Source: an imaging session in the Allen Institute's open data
# Motor cortex follows a spout that its chosen neuron only partly controls

A mouse was supposed to draw a water spout toward its mouth by activating one neuron in motor cortex. It succeeded on its first 26 trials and on only a third of the rest. The collapse owed little to any change in that neuron's firing. At first, flicker in the optical signal was usually enough to bring the spout in. Then the tissue dimmed, and success came to depend on the cell's occasional bursts.

This accident made a useful experiment. The spout took hundreds of single steps at moments largely set by noise, so the effect of the spout on the cortex can be separated from the effect of the cortex on the spout. About a quarter of the neighbouring cells answered those steps within a fifth of a second. One answered more strongly as the spout came near. An overlapping group followed licking, and was already active as a group before the task began. This patch of motor cortex carried a prompt account of the spout without gaining better control over it.

## The circuit and the task

Neurons in the upper layers of motor cortex combine input from sensory cortex and thalamus with input from one another, and pass the result to the deeper cells that command movement. A brain-computer interface bypasses that output. It ties reward to one chosen cell, the conditioned neuron, and leaves the brain to discover which cell that is.

In other work with this task, mice raised their success rate within about 40 trials, and the conditioned neuron roughly doubled its response while most of its neighbours changed little (Daie and colleagues, 2026 preprint). In that study a pole attached to the spout let the whiskers sense its approach.

Here 37 hand-picked cells were imaged 19 times a second, 125 micrometres deep in the primary motor cortex of a four-month-old male mouse. The mouse carried the red calcium indicator jRGECO1a under the Thy1 promoter, which labels cortical pyramidal neurons (Dana and colleagues, 2018). The cells are therefore probably excitatory neurons near the top of layer 2/3. The mouse was also prepared for labelling noradrenaline neurons, but nothing here measures them. How much training it had already received is unknown.

After 108 seconds of imaging with no stimulus, the mouse performed 171 trials in 34 minutes. Each began with the spout withdrawing and a tone sounding. A fixed threshold was set at about the conditioned neuron's median brightness before the task. Whenever the cell exceeded it, the spout could advance in steps of 0.68 millimetres, more often the brighter the cell. Nine steps within ten seconds counted as arrival, after which a lick released water. The spout arrived on 74 trials, and the mouse drank on 69.

Responses below are changes in fluorescence as a percentage of each cell's resting brightness. Uncertainties and shaded bands are standard errors. All measurements come from this one session.

## Fading fluorescence set the success rate

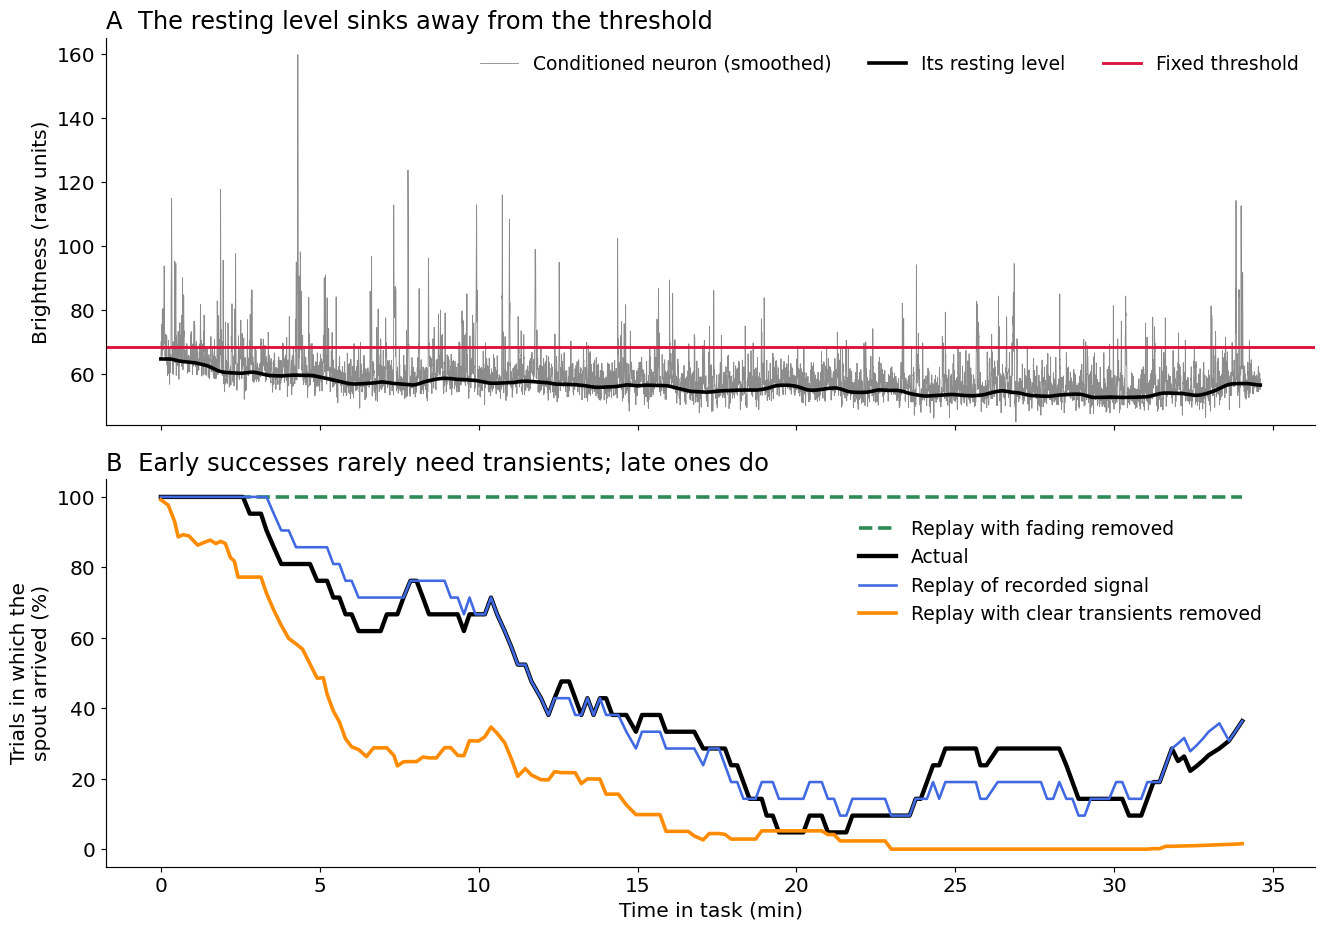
The spout arrived on 46 of the first 57 trials, 15 of the next 57 and 13 of the last 57. Meanwhile the conditioned neuron dimmed by 17%. All 37 cells dimmed, by a median of 18%, but the threshold stayed where it was.

That small loss mattered because the signal was noisy. In the first minute the threshold lay only 0.2 standard deviations of frame-to-frame noise above the cell's typical brightness. Late in the session it lay 1.7 above. A single bright frame could trigger a step, and only 37% of approach steps followed a clear calcium transient, the brief brightening that marks a burst of spikes.

Replaying the recorded signal through the task's rule reproduces the outcome of 90% of trials. With its clear transients replaced by quiet moments, the cell still earns about 21 arrivals in the first 26 trials, and about 30 in the first third against the real 46. It earns only about 5 in the second third and none in the last. Noise thus supplied most steps, but about half of all arrivals needed real bursts. With the fading removed, the recorded signal succeeds on all 171 trials.

Bleaching of the indicator is the likeliest cause. Loss of focus fits poorly, since a 3-micrometre shift in depth changed brightness by less than 2%. Bleaching may not be the whole story, however. The cells did not fade during the short period before the task, and their fast initial drop, 7% within three minutes, could include a settling of arousal.

## The conditioned neuron showed no lasting increase

The conditioned neuron averaged 6.8% above rest during trials in the first third of the session, 4.2% in the second and 5.2% in the last. There was no upward trend, either overall or across the first 40 trials. Large transients, those above 30%, came 4.2, 1.6 and 3.3 times a minute. The late recovery could be the beginning of learning, but it did not regain the starting level.

The cell's activity was also no better timed than chance, although trials filled most of the session and left little to gain from timing. Its replayed signal yields 79 arrivals with the true trial starts, and 77 with starts displaced at random by up to half a minute (95% range, 67 to 87).

Its bursts did come to decide the outcome. A large transient occurred in half of the successful approaches in the first third and in 12 of 13 in the last, compared with 16% of failed trials. The cell became more necessary without becoming more active.

Unexpectedly, it was most active before the task. It then averaged 16% above rest, whereas no equally long stretch of the task exceeded 8%. The task may have suppressed it, or it may have been chosen during an unusually lively spell.

A plausible reason for the lack of learning is that reward taught too little. Early rewards mostly came whether or not the cell burst, and by the time bursts were essential, rewards had fallen from 4.2 to 0.8 a minute. The mouse may also have lost interest, since it left 4 of its last 13 arrivals unclaimed. One session cannot test these explanations.

## Ten neighbours answer a single step of the spout

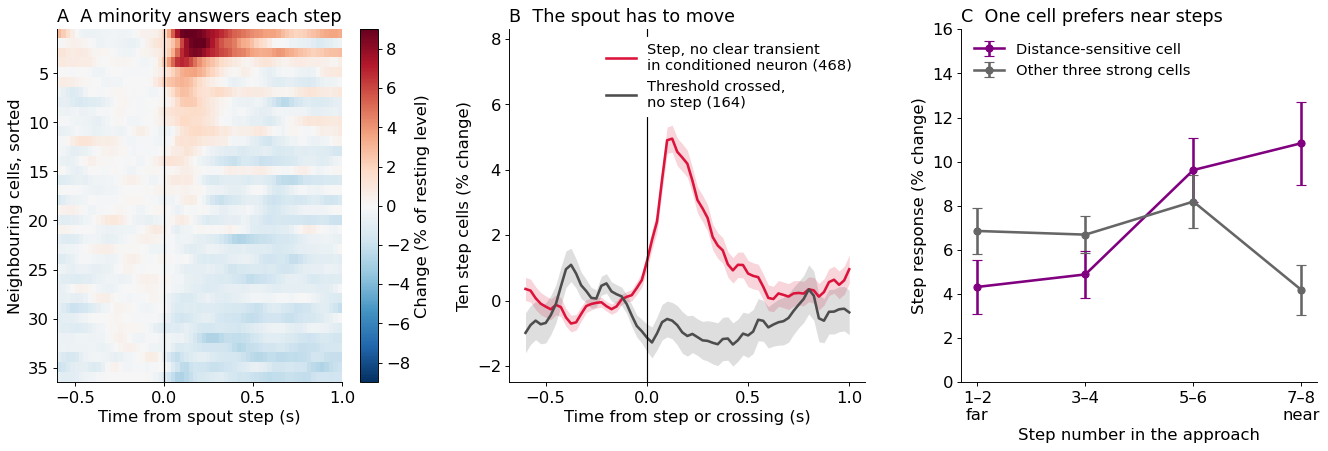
The spout made 553 isolated steps away from trial starts and from any detected lick. Ten of the 36 neighbouring cells brightened after these steps more than at random times. Four responded strongly, by 5 to 8% over the first 0.3 seconds, and six by 1 to 3%. The pattern of responses across cells was nearly identical in the two halves of the session (correlation 0.95).

The responses were fast and brief. The four strong cells peaked between 0.10 and 0.20 seconds after the step. The quickest had fallen to half by 0.2 seconds, while the other three took about 0.4 seconds.

These step cells might simply share input with the conditioned neuron, whose brightening triggers the step. The noisy trigger argues against this. They rose by 3.9 ± 0.3% after steps in general, and by 3.8% after the 468 steps that no clear transient preceded. When the conditioned neuron crossed threshold but no step followed, they changed by −0.9 ± 0.5%. Even between trials, with no earlier step response fading, such crossings were followed by a rise of only 1 to 2%. Six of the ten individually responded more to steps than to crossings.

Step commands sent when the spout was already at its end stop also evoked nothing. That is weaker evidence, because the last two real steps of an approach evoked little as well, in a small sample. The other 26 neighbours did not brighten on average, which rules out a flash across the whole field. Brain motion was logged only once a second, too slowly to exclude a jolt, but the cells' differing time courses look more like firing.

The probable source is sensory input. Whisker sensory cortex densely innervates the whisker region of motor cortex and can drive it rapidly (Sreenivasan and colleagues, 2016). A step could reach this patch as a touch, a vibration or a sound, or provoke a twitch that the cells then reflect. The recording cannot choose among these.

The feedback stayed available as performance collapsed: the step response was 3.2, 4.5 and 3.7% in successive thirds. It did not measurably feed back into the conditioned neuron, which was no more active after a step than after a crossing without one. One step therefore did little to bring on the next.

## Two cells carry the spout's distance in different ways

All steps were the same size, yet one of the four strong cells treated them differently. It rose by 3.9 ± 0.9% for the first three steps of an approach and by 11.4 ± 1.4% for the sixth to eighth. This near tripling held in both odd and even trials and in failed trials alone. Time elapsed in the trial did not explain it. The other three strong cells showed no such growth. This cell was also the one most active during drinking, although its preference for near steps remained when no lick was detected within five seconds.

A different cell, outside the ten, favoured a distant spout. It switched on as the spout withdrew and stayed on for seconds, declining from 8.0% early in failed trials to 3.6% at their end. Between steps, its level fell by about one percentage point for each step the spout had taken, even allowing for elapsed time. One more cell showed a weaker decline of the same kind.

Distance was thus reflected in the size of a brief response in one cell and in a sustained level in another. A nearer object bending the whiskers more would explain the first. Searching movements toward an absent spout could explain the second. Both are guesses, and expectation of water or a mouth preparing to lick would fit the first equally well. Clear distance signals were rare in this sample, and no cell held a reliably higher level for a nearer spout once elapsed time was allowed for.

## The start of a trial excites the step cells, then quiets the population

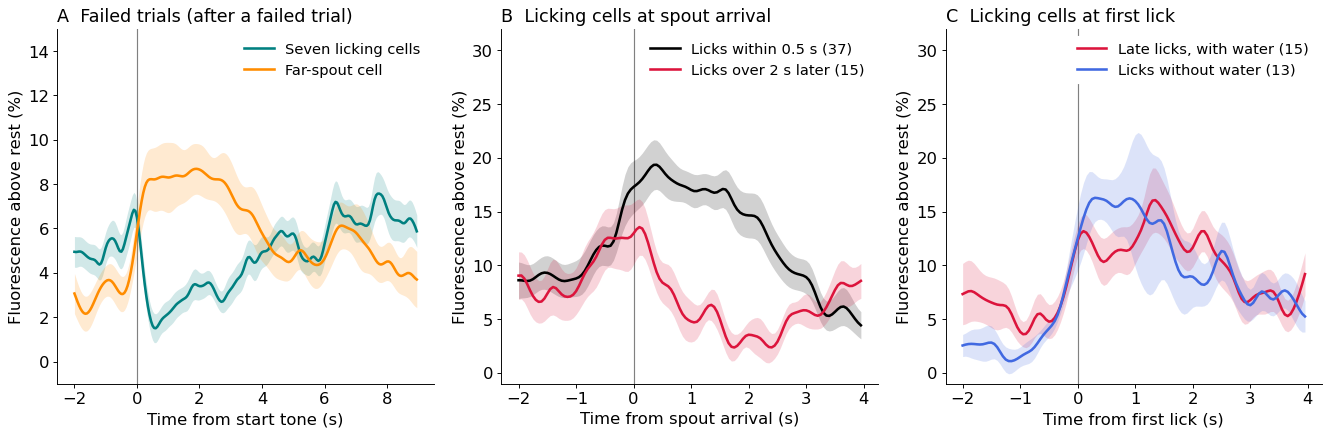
The burst of activity at the start of each trial looks like a response to the tone, but it begins too early. The spout started back 0.18 seconds before the tone, and the step cells were halfway to their peak about 0.1 seconds before the tone sounded. Cells that responded most to forward steps also responded most at this moment (correlation across cells 0.87). They appear to register movement of the spout in either direction.

A broad dip followed, which either the withdrawal or the tone could have caused. On the 97 trials that came after a failure, where drinking could not confuse the picture, 31 of the 37 cells dimmed, 14 of them reliably. The average loss was 1.6%. It was deepest about half a second after the tone and gone by two seconds, and it survived correction for measured brain motion. Its size varied considerably, being largest in the first third of the session and faint in the second. Only two cells rose reliably, one of them the cell that favoured a distant spout.

The cells that would later accompany licking recovered slowly (left panel). During failed trials they climbed from 2.4% above rest shortly after the tone to 5.8% near the deadline, even when no lick was detected. This could be growing readiness to lick, or tongue movements that missed the spout.

Local inhibition is one possible cause of the dip. In whisker motor cortex, stimulating sensory cortex produces excitation and then inhibition, though only for about a tenth of a second. A longer quieting comes when whisking begins, as about half of layer 2/3 neurons reduce their firing (Sreenivasan and colleagues, 2016). Because the dip here is small and widespread, some of it may belong to the surrounding mesh of axons and dendrites, or to changes in blood flow.

## Seven cells follow licking, with or without water

Drinking split the population. From 0.5 to 2.5 seconds after the rewarded lick, seven cells were on average 8.3% above their session mean, which itself lay about 7% above rest. Twelve others were 2.6% below their mean. Five of the seven were also step cells. One peaked 0.2 seconds after the first rewarded lick and then declined, while the other six stayed raised for about two seconds in no reliable order.

The mouse's occasional hesitations show what these cells follow. When it licked promptly, they were 10.6 ± 1.4% above their mean around a second after the spout arrived. On 15 trials it waited more than two seconds, and at the same moment they were 1.5 ± 1.5% below their mean. They rose when the licking finally came (middle and right panels). They also rose in 12 of 13 bouts in which the tongue touched the spout but earned nothing.

Neither arrival nor water therefore explains their sustained activity. Movement of the tongue and face, or the touch it produces, probably does. The brain also moves during licking, but removing the part of the signal that measured motion could explain only reduced the response from 8.3 to 6.2%.

The twelve suppressed cells are harder to interpret. They barely dimmed during dry licking, which might make them sensitive to water. But dry bouts were short, a median of 3 licks against 13, so the amount of movement could equally account for the difference.

## The licking group exists before the task starts

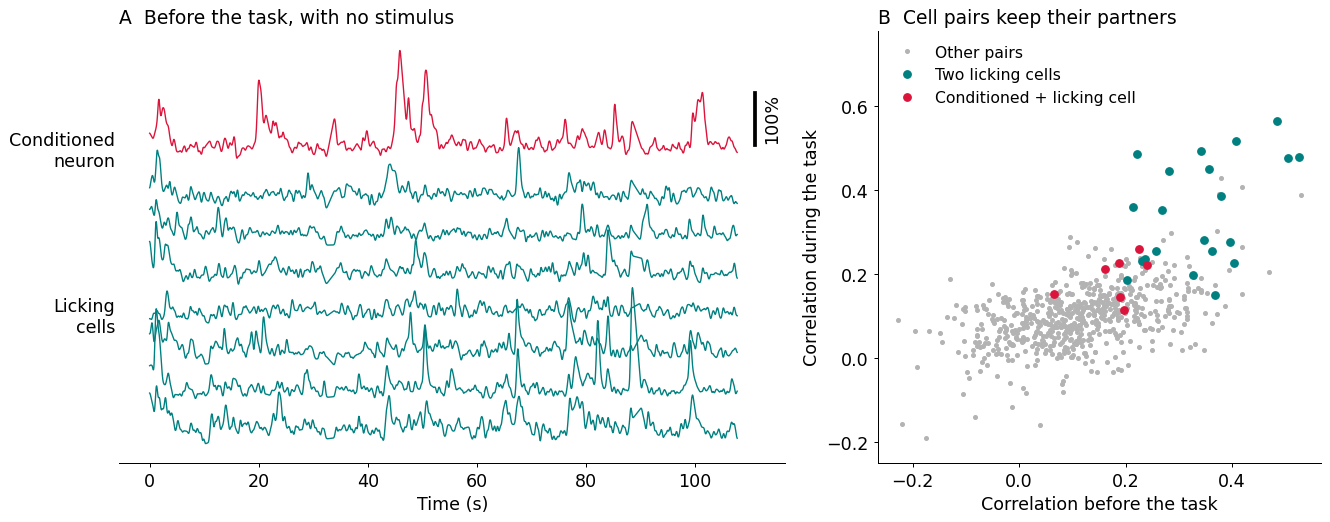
With no trials running, the seven licking cells already rose and fell together. Their average pairwise correlation was 0.34, against 0.11 for all other pairs, and none of 5,000 random groups of seven matched it. During the task the figures were almost the same, 0.35 and 0.10. Removing the signal shared with the rest of the field left the group's resting correlation at 0.27. No two cells shared enough frame-to-frame noise to be one cell counted twice.

The resemblance extended across the population. Over all 666 pairs, correlation before the task predicted correlation during it with a coefficient of 0.55, where shuffled cell identities never exceeded 0.19.

The conditioned neuron was a loose associate of the licking group. It correlated with the group's average at 0.28 before the task, when it could not move anything, and at 0.29 during it. Half an hour of controlling the spout left that link unchanged.

Shared input or recurrent connections could bind these cells. So could spontaneous movements of the mouth, which were not measured at rest. Six of the seven were picked almost consecutively, so they may also lie close together and share light from the same processes. Their grouping predates this day's task, although it may have been shaped by earlier training.

## What this session suggests

This small sample of upper-layer motor cortex registered that the spout had moved and when the mouse was licking, and two cells reflected roughly how far away the spout was. The step cells kept reporting while rewards dwindled. Despite this prompt feedback in its neighbours, the conditioned neuron showed no clear learning within the session.

No pupil, whisker or body measurements were available, so arousal and unseen movements remain possible contributors to every slow signal described here. The weakest responses may also include light from neighbouring processes. The firmest results are the fast responses of a few cells to single steps, and the finding that most of an opening run of perfect trials required no clear bursts from the neuron being rewarded.

